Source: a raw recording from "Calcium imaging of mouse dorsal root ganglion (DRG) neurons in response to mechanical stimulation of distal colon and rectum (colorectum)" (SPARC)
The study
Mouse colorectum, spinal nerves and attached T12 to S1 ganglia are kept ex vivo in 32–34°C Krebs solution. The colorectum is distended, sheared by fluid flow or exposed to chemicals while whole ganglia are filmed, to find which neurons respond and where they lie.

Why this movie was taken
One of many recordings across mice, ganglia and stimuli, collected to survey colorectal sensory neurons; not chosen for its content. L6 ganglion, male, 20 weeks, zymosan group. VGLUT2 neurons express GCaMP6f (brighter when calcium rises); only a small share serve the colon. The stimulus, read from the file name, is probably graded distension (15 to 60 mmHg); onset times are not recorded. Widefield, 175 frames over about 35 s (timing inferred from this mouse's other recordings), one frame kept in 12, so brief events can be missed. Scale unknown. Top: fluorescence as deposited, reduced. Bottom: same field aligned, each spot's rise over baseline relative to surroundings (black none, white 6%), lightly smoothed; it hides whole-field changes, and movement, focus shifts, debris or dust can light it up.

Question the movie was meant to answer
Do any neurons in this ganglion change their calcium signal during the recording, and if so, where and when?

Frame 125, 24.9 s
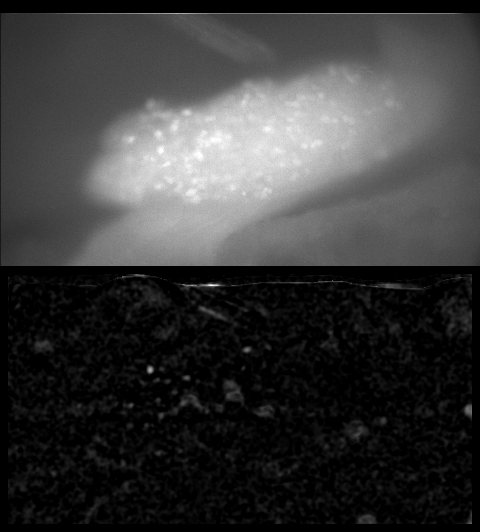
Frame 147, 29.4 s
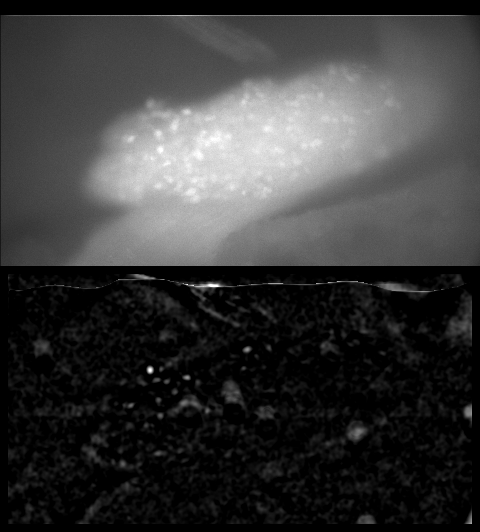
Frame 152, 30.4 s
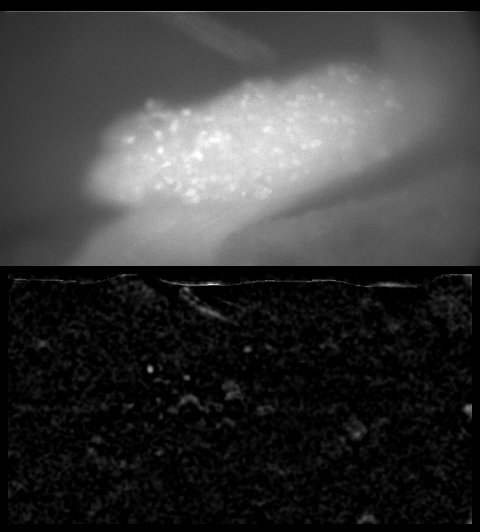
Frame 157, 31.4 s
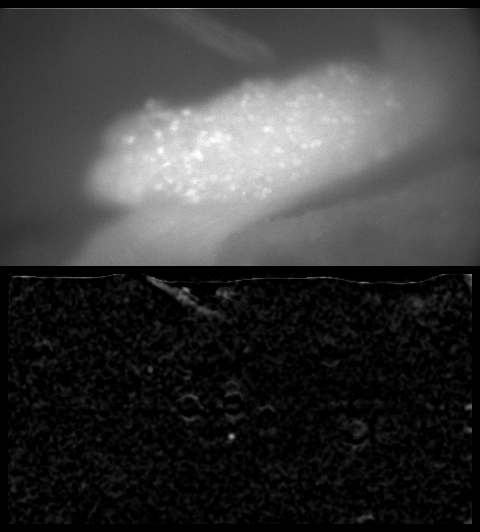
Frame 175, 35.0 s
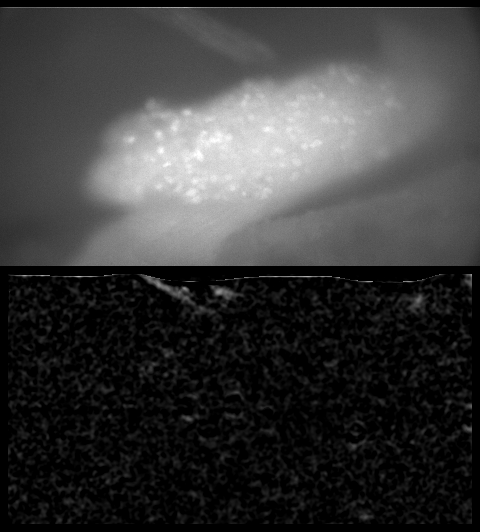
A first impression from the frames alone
A neuron silent through all four displacements fires once, about a second after the largest displacement begins to relax: candidate off-response. Seen: a compact, soma-sized spot is absent through 30.8 s, appears at 31.0 s, is bright at 31.4 s, dips at 32.0 s, recovers near 32.4-33.0 s and is gone by 34.4 s. The tissue is then nearly still, and the shadow arcs beside the cell barely change from 33.0 to 34.0 s while the spot fades. The tissue passed through similar positions at 17.3-17.9 s and 23.9-24.7 s without this spot, which argues against a positional artefact. Known: spikes invading a soma raise GCaMP6f, and some mechanosensory afferents fire when stimulation is removed. Inferred: this could be an afferent excited by release of gut distension or by recoil of the pulled nerve, recruited only after the largest step. Chance spontaneous firing is equally possible with one event.

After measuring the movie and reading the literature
One nerve cell brightens once after gut release
One sensory neuron in the ganglion really did brighten about a second after the last and largest step was let go, but it did so after 1 of 4 releases here and 0 of 4 in a repeat trial, and active cells overall fired after releases no more often than chance, so a response to release is not shown.

The claim that matters, that this neuron responds to release, rests on one event. The cell fired after 1 of 4 releases in this movie, and nothing appeared at its place after 4 releases in a repeat trial or in two shear recordings, where added events of half its size were recovered every time. Two of those three recordings are at another focal plane, so the real cell could have been dimmer there. Counting automatically over the active cells of three distension movies, 5 of 22 onsets fall in release windows that cover about a fifth of the time. That is what chance predicts.

The event itself is real. It is visible in the deposited fluorescence, where the cell gains about 7 grey levels while its surround stays flat, and its 3.65% step is about twelve standard deviations across 546 control sites. It appears at 31.0 s, peaks at 31.4 s, dips, peaks again near 32.4 s and decays with a time constant near 1.2 s. That would fit two spikes or short bursts read by GCaMP6f, whose single-spike transients last about 1.3 s here. When the ganglion lay at the same displacement earlier, the cell stayed below 0.9%. Its centre stays put while it is bright, and it lies outside the dust ring. Smoothing of the lower panel did not create it, but keeping one frame in 12 hides single spikes and blurs the onset.

The timing is as described. The four displacement steps fit the published 5 s protocol, and the last begins to relax near 30.0 s. The tissue is still settling by about two pixels while the signal persists.

Sporadic firing is my first choice, at about 65%. One neighbour has four onsets, none after a release, and cells in an L1 ganglion fire at times unrelated to steps. A shift test for the target gives p = 0.085.

Two results go against that choice. The largest step was given once per trial, so a high-threshold off-response had few chances. And a second L6 neuron has onsets after 3 of 4 releases in the repeat trial. I chose that cell after seeing its trace; it is silent in the main movie and fires in both shear movies.

The cause is untested: gut release, nerve recoil and chance cannot be separated without repeated large steps, recorded pressure and an unstimulated control. The source text sorts neurons only by responses during stimulation. The nearest paper opened, PMC6513768, does the same in the sections read. What is left as new is one unrepeated transient.

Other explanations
1. Release-evoked firing (colonic recoil, rebound contraction, outlet flow, afterdischarge, or recoil of the nerve root itself, which moves the ganglion about 9 px): about 30%. For: onset 1.0 s after release; neuron y175,x282 in Lyr1_2d has onsets at f55, f121 and f157, all in release windows, with compact rises in gap 1 (z 11) and after the last step (z 14-17); circular-shift 0 of 165 shifts as extreme. Against: that cell was chosen after the fact, its gap-3 rise (z 5.7) is exceeded by 54 pixels elsewhere, mostly dust, it shows little in gap 2 (z 2.4), has 2 further onsets outside windows, and is silent in the main movie. For the target: 1 event, 0 of 4 in the repeat. Gut and nerve-recoil causes cannot be separated.
2. Movement, focus or dust artefact: about 3%. Against: matched-position frames dark, fixed centroid, no dipole, flat focus metric, outside the dust ring.
3. Non-neuronal source (satellite cell, debris): about 2%. Against: fast rise, 1.2 s decay, stationary soma-sized shape. Not tested directly.

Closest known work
Nearest opened: PMC6513768, same group, L6 GCaMP6f during the same graded distension. Same preparation type; it classifies only responses during distension or shear, with no off class in the sections read. What is left as new is one unrepeated transient after release.
PMC7991386 (opened): same protocol and dual-plane rig; single-spike transients last about 1.3 s, which fits each peak here; no off-responses.
PMC11017743 (opened in part): spontaneous calcium transients in inflamed-mouse L4 DRG in vivo. Same kind of sporadic soma activity, and the closest match to my preferred reading; differs in indicator (GCaMP6s), ganglion and in vivo setting.
PMC3791392 (opened in part): stretch-activated firing of mouse colorectal afferent endings under maintained stretch; no release response in the passages read.
PMC6288476 (opened in part): review; mesenteric afferents often adapt rapidly to distension, no off-discharge in the passages read.
PMC13254814 (opened in part): bladder afferent classes by filling; no off class in the passages read.
PMC12140901 (not opened): clustered spontaneous DRG firing with vascular movement after nerve injury, a lead only.

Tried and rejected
Positional or dust artefact: rejected by padding-matched frames and stationary centroid. Focus shift: metric flat. Duplicate frames: none in the four L6 movies. Simultaneous two-plane recording of one trial: rejected, because neuron y175,x282 is seen in both planes with unrelated time courses in the two shear movies and displacement profiles differ between the two distension movies. Hand count of onsets (4 of 7 in release windows, binomial p about 0.03): withdrawn. It used only L6 cells picked by eye; automatic counting over all active cells in three movies gives 5 of 22 and 3 of 14, no excess. Limit of that test: onsets within a cell are not independent, the cells were picked from the strongest sites, and added events do not test loss of brightness at another focal plane.

